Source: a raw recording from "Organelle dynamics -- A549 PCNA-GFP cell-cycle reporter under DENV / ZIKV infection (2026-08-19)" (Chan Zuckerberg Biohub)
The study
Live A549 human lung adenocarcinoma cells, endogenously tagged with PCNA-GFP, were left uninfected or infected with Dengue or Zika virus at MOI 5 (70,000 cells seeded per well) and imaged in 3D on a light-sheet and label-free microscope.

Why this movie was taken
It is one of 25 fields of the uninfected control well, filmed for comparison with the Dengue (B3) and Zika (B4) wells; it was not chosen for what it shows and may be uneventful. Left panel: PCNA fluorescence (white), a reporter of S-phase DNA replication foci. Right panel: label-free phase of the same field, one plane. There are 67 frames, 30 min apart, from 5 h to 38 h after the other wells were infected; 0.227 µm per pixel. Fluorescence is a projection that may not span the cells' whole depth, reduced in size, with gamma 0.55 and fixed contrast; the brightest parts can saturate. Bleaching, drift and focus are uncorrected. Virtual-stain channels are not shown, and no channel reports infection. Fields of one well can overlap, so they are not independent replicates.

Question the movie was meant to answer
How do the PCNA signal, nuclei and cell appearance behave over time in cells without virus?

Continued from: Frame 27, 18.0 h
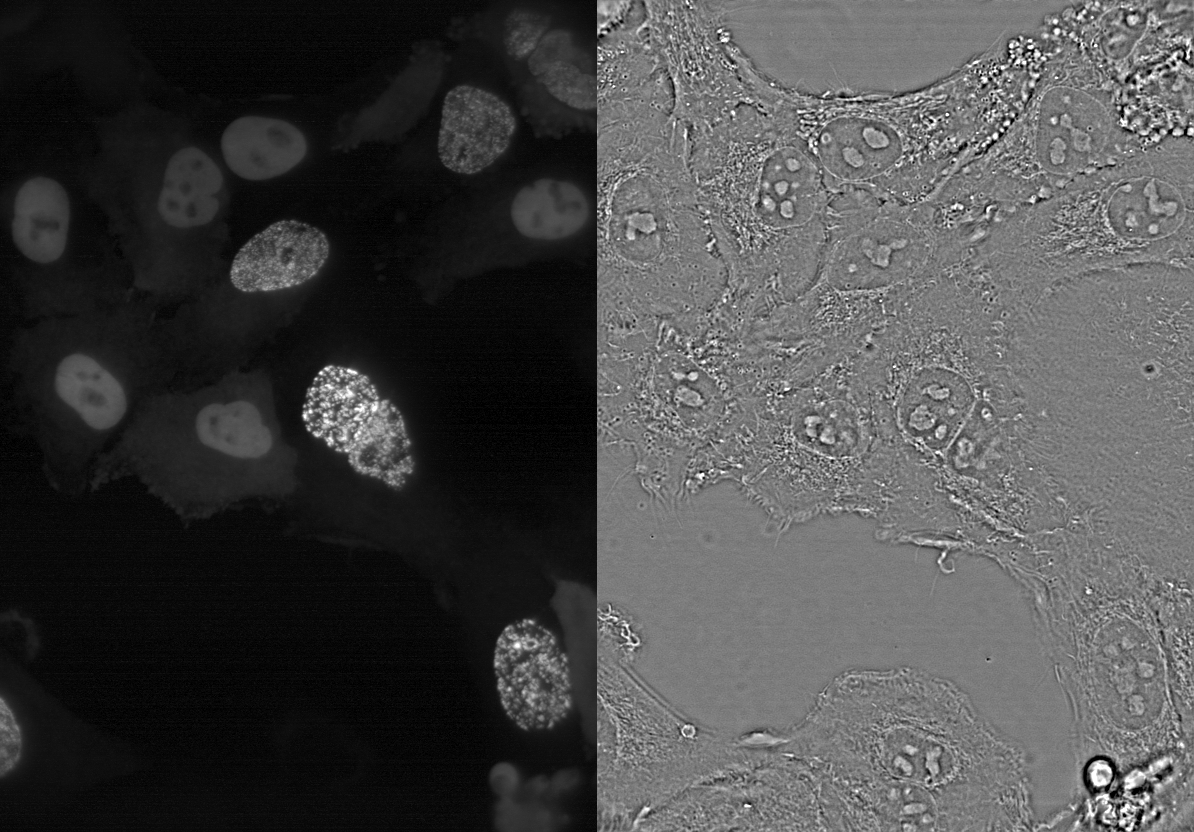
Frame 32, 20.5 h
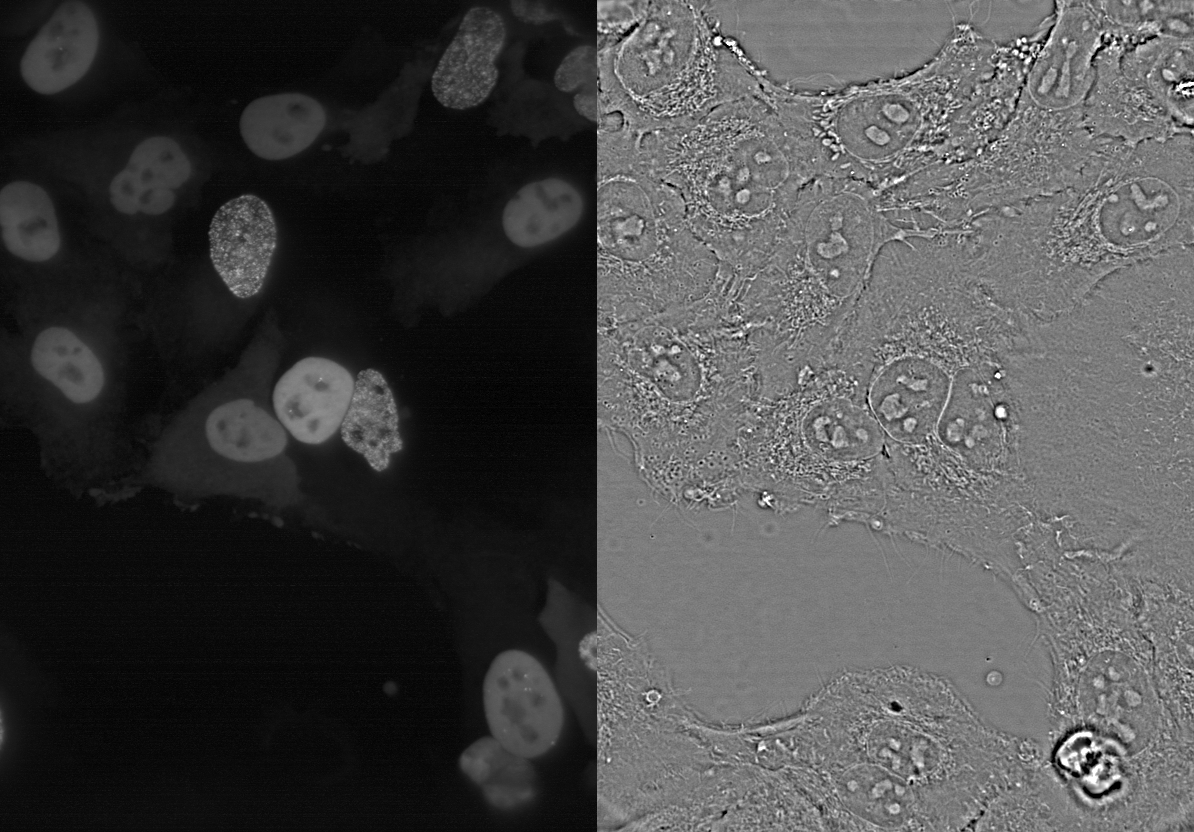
Three nuclei complete S phase almost together, although nothing here suggests their cells are coordinated. In the lower central nucleus, foci merge into large, intense clusters by 19.0 h, thin to isolated spots at 19.5 h, and nearly vanish by 20.0 h over a much brighter nucleoplasm. This repeats the earlier late-replication and clamp-unloading sequence, after at least 14 h of S phase. The lower right nucleus also loses its coarse foci between 19.5 and 20.0 h. A nucleus entering view at the upper left does the same. A few pinpoint foci remain in the first two, probably the last replication sites or repair. All three now fit early G2; if the roughly 3 h G2 seen earlier holds, mitosis should come near 23 h.

The lobed nucleus no longer overlaps the lower central one and keeps fine early-S foci, confirming separate cell-cycle states despite contact. The nucleus that entered S near 11.5 h is still replicating about 9 h later. The upper central daughters remain smooth, consistent with G1 7.5 h after division.

The blebbing cell at the lower edge shrinks to a compact, refractile cluster beside the lower right nucleus by 19.5 h and does not spread again, so it has probably died. Its neighbours keep cycling.

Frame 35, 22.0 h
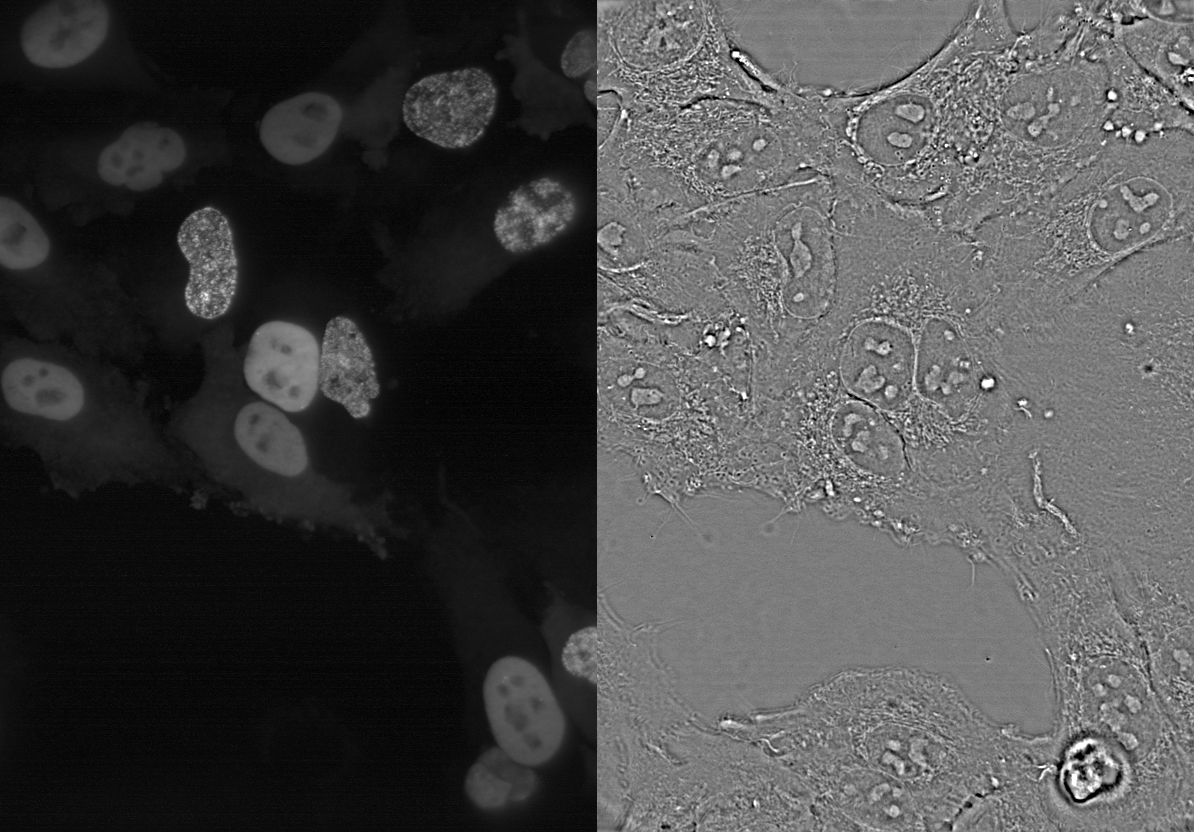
The nucleus at the right edge of the sheet has entered S phase, so its smooth PCNA marked G1. It is even at 21.0 h, patchy by 21.5 h, and crowded with bright clusters over a darker background by 22.0 h, as clamps are probably drawn from the diffuse pool onto newly fired origins. These coarse clusters within an hour again show that coarse foci alone do not mean late S.

The lower central and lower right nuclei stay smooth about 2 h after S phase, consistent with G2. Pinpoint foci in the lower central nucleus fade, suggesting its last replication or repair sites are being cleared. The lower G1 daughter slides and turns beneath it, and the close-packed nuclei flatten against each other.

The replicating nucleus above them bends into a kidney shape by 21.0 h without losing its foci, so migration forces probably deform it while synthesis continues. A brighter focal cluster then forms at one end.

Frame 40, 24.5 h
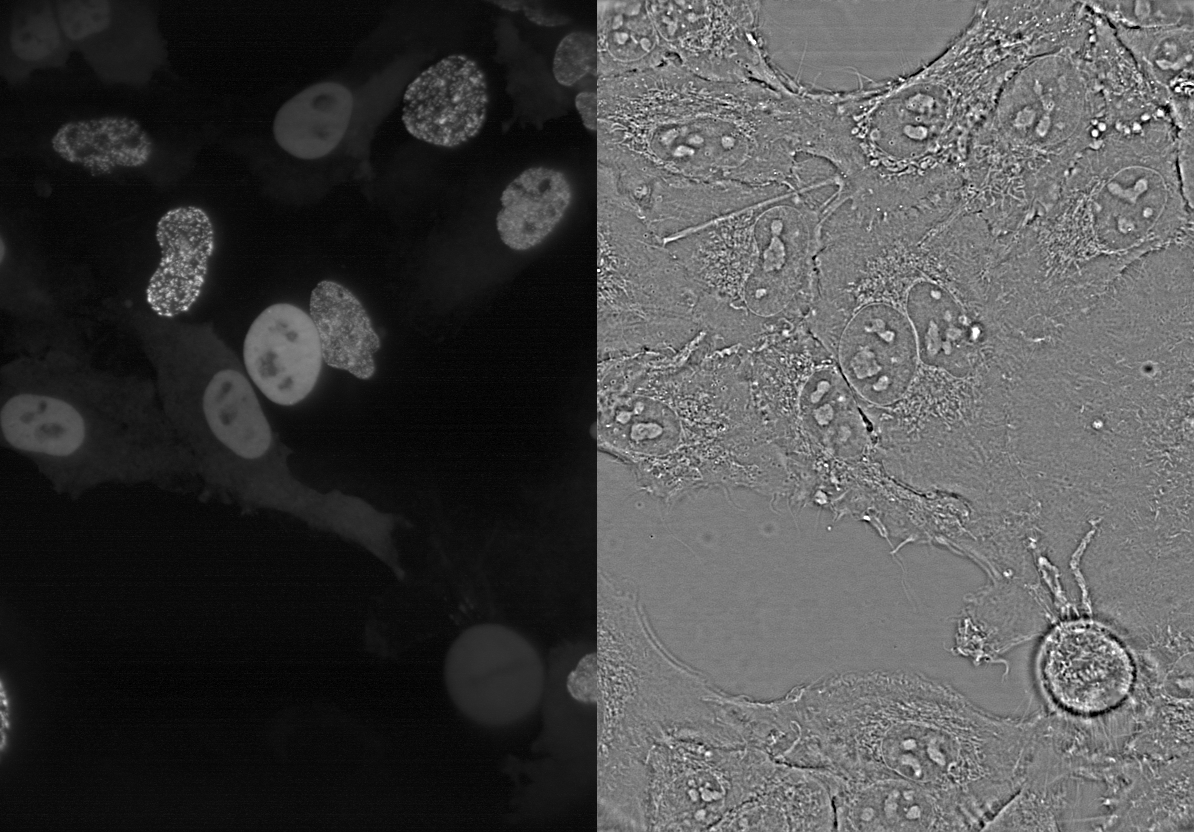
Two more cells turn G2 into mitosis, but G2 length varies. In the upper left cell, probably the one whose foci vanished near 20 h, PCNA fills a rounded body at 22.5 h, two daughters lie there by 23.0 h, and by 24.5 h they have faint nuclei. The lower right cell still has an intact, smooth nucleus at 24.0 h, then at 24.5 h it is a sphere filled with dim PCNA and crossed by a darker bar, as expected of a metaphase plate after envelope breakdown. It rounds about 4.5 h after S phase, and thin strands beside it are probably retraction fibres. The lower central nucleus stays smooth, overshooting my 23 h estimate.

The two upper central daughters part company in the cycle. The upper one, now multilobed, enters S phase: its nucleus turns patchy at 23.5 h and fills with foci by 24.0 h, after a G1 of about 11 h. Its sister, beneath the lower central nucleus, is still smooth.

The kidney-shaped nucleus narrows sharply at its waist at 24.0 h, then partly relaxes, while its foci brighten and enlarge, probably reflecting mid S. The right-edge nucleus's initial clusters give way to finer, more even foci, supporting early S.

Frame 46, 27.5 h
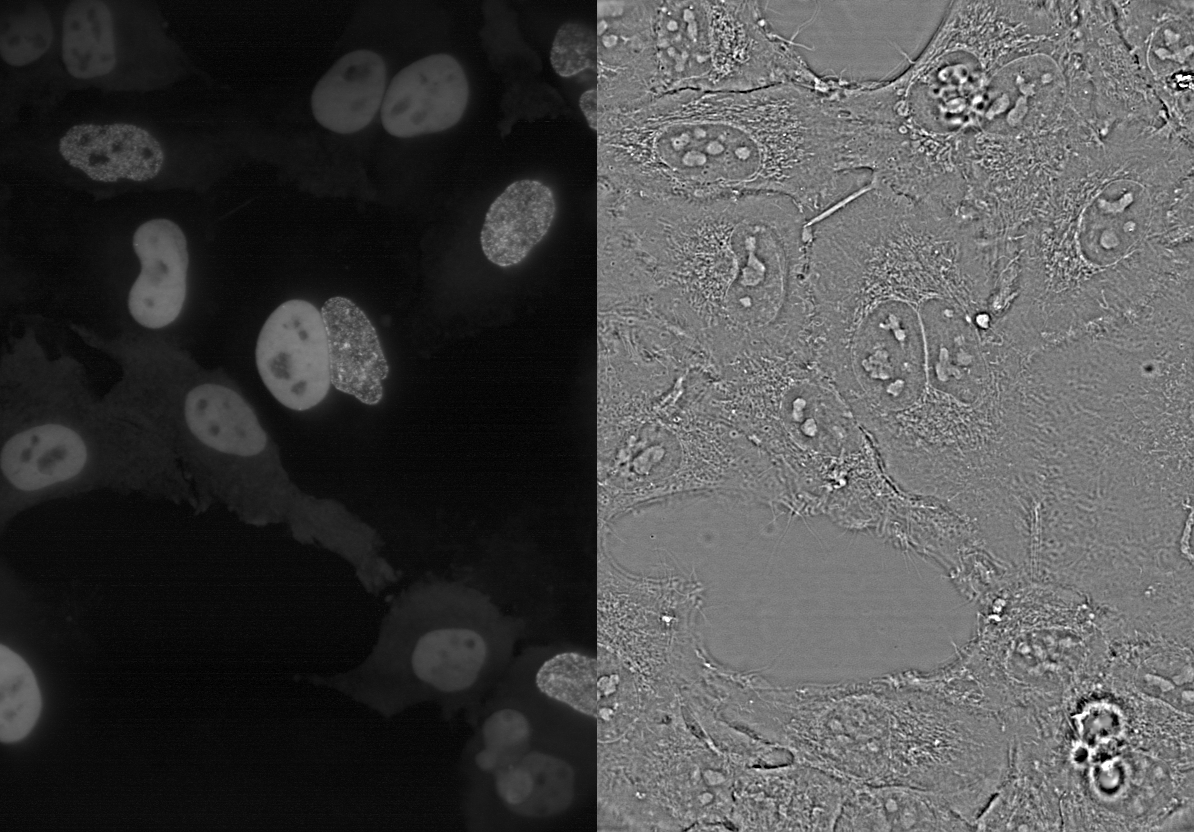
Three nuclei finish S phase within about an hour. In the kidney-shaped nucleus, foci merge into large, intense clusters by 26.5 h, then all but a few pinpoints vanish by 27.0 h, leaving smooth PCNA. This nucleus entered S near 11.5 h, so its S phase lasted about 15.5 h. The upper right nucleus, which entered near 10.5 h, loses its last spots by 27.0 h, an S phase of about 16 h, and the lower left-edge nucleus follows the same course. The abrupt final step again fits the last heterochromatin forks terminating and releasing clamps.

The mitotic cell has divided by 25.0 h, and both daughters rebuild nuclei. One flattens and has a smooth nucleus by 26.0 h. The other's nucleus is dimmer and overlain by round, PCNA-containing, refractile bodies. These resemble the remains of the cell that probably died here by 19.5 h, so they are more likely its debris than blebs of the daughter.

The lobed nucleus's foci brighten and gather at its rim, probably approaching mid S. The lower central nucleus remains smooth 7.5 h after replication, so it may be in prolonged G2 or arrested. The lower of the two upper central daughters is still without foci 14.5 h after division, while its sister has replicated since about 24 h, so G1 length varies even between sisters.

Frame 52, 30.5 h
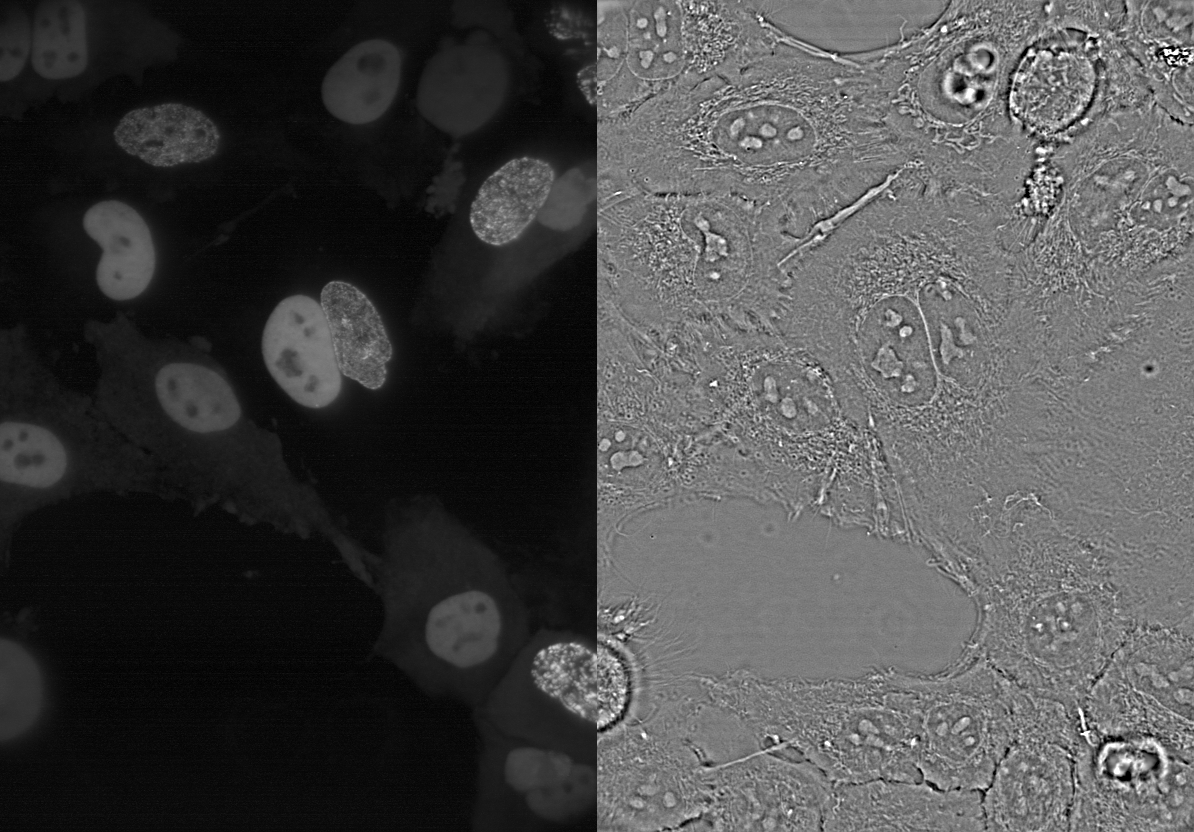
Two cells that finished S phase near 27 h now enter mitosis, after a G2 of about 3.5 h. The lower left-edge cell keeps an intact, smooth nucleus until 29.5 h. By 30.0 h it is a rounded body filled with dim PCNA, as expected after envelope breakdown, with fine retraction fibres around it. The upper right cell follows at 30.5 h, leaving a blebbing, PCNA-containing process behind as it rounds. The kidney-shaped nucleus, which left S at a similar time, stays intact, and the lower central one remains smooth 10.5 h after replication, strengthening the case for a G2 delay or arrest.

The large lower cell with almost no PCNA signal also divides. In phase it draws in its edges at 28.0 h, by 28.5 h is rounded around two parallel bands that are probably anaphase chromosomes, and lies as two flat daughters by 29.0 h. It therefore cycles, and probably replicates with untagged PCNA or too little tagged protein to detect.

The lower right-edge nucleus's foci coarsen and brighten, probably moving into mid to late S. The lobed nucleus keeps its lined rim, consistent with mid S.

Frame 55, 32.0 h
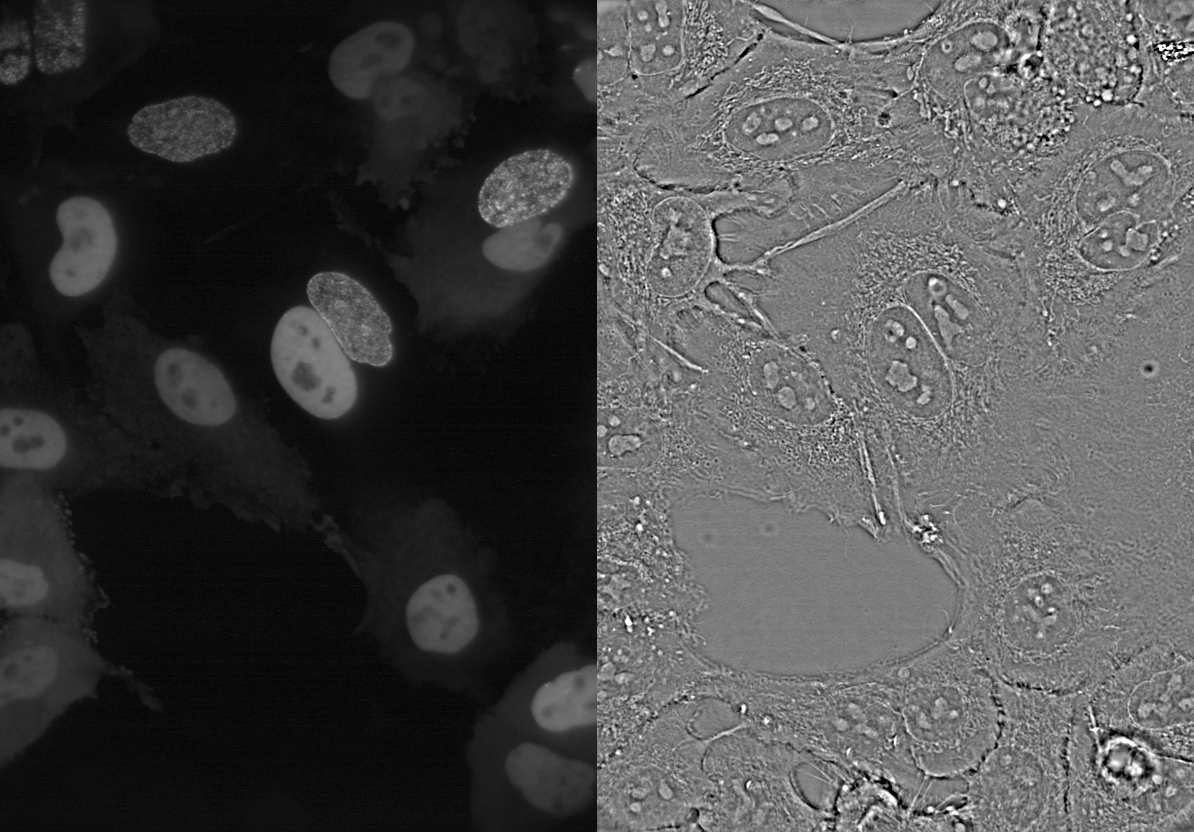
Both mitotic cells complete division, and their daughters begin returning to interphase. By 31.0 h the left-edge cell and the upper right cell have each become two blebbing, PCNA-filled bodies. The left-edge daughters spread quickly into the open gap and re-concentrate PCNA in small nuclei by 31.5 h, as expected when new envelopes resume import. One upper right daughter also shows a small nucleus by 31.5 h; the other's stays indistinct.

The lower right-edge nucleus finishes S phase: its foci thin to a few large spots by 31.5 h and are gone at 32.0 h, leaving smooth, brighter PCNA. Meanwhile, two adjacent upper left nuclei enter S about an hour apart: the one at the edge has foci by 31.0 h, its partner only between 31.5 and 32.0 h. They have stayed side by side since the division near 23 h, so they are sisters whose G1 lasted about 8 and 9 h.

Another cell without detectable PCNA rounds at the lower edge by 31.5 h with fibres around it, probably in mitosis. The kidney-shaped nucleus stays intact 5 h after S, although its cell's margin retracts; the lower central one reaches 12 h.

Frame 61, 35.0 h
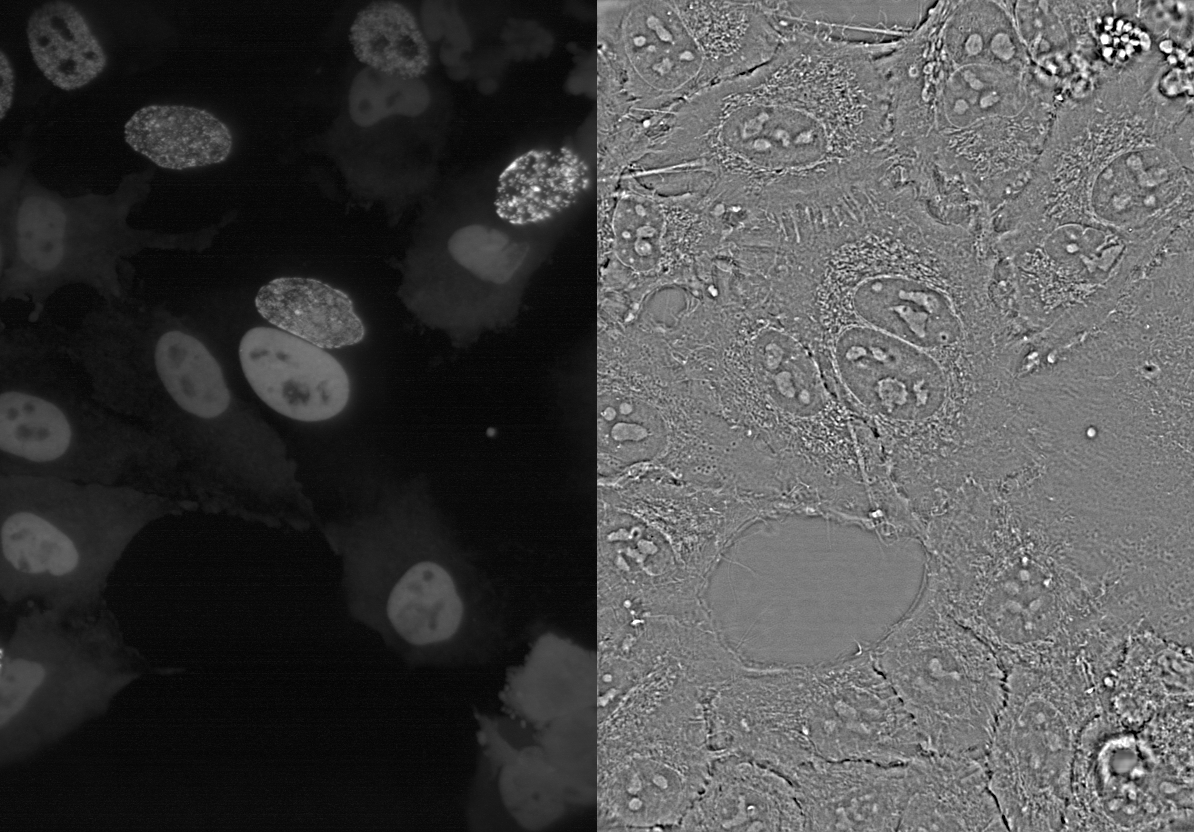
The kidney-shaped cell completes its delayed G2 and divides, as does its lower right neighbour, so neither is arrested. PCNA fills a rounded body at 32.5 h in the kidney-shaped cell, about 5.5 h after replication, and the body elongates toward the field edge by 33.0 h. The daughter in view blebs, regains a faint nucleus by 34.5 h and spreads. The lower right-edge cell rounds at 33.5 h, only about 1.5 h after its last foci vanished, and becomes blebbing bodies by 34.0 h, widening the G2 range. The lower central nucleus, still smooth at 15 h, remains the outlier.

The upper nucleus with two large nucleoli, smooth since the movie began, enters S phase: fine foci appear at 32.5 h and fill it by 33.0 h as origins fire. It had therefore waited at least 27 h in G1, or in a reversible quiescence that this marker cannot separate from G1. In the nucleus at right, foci gather into large, intense clusters, probably late S. The lobed nucleus keeps its bright rim and has replicated for about 18 h.

The left-edge daughters rebuild larger, smooth G1 nuclei, and their advancing margins help shrink the cell-free gap to an oval.

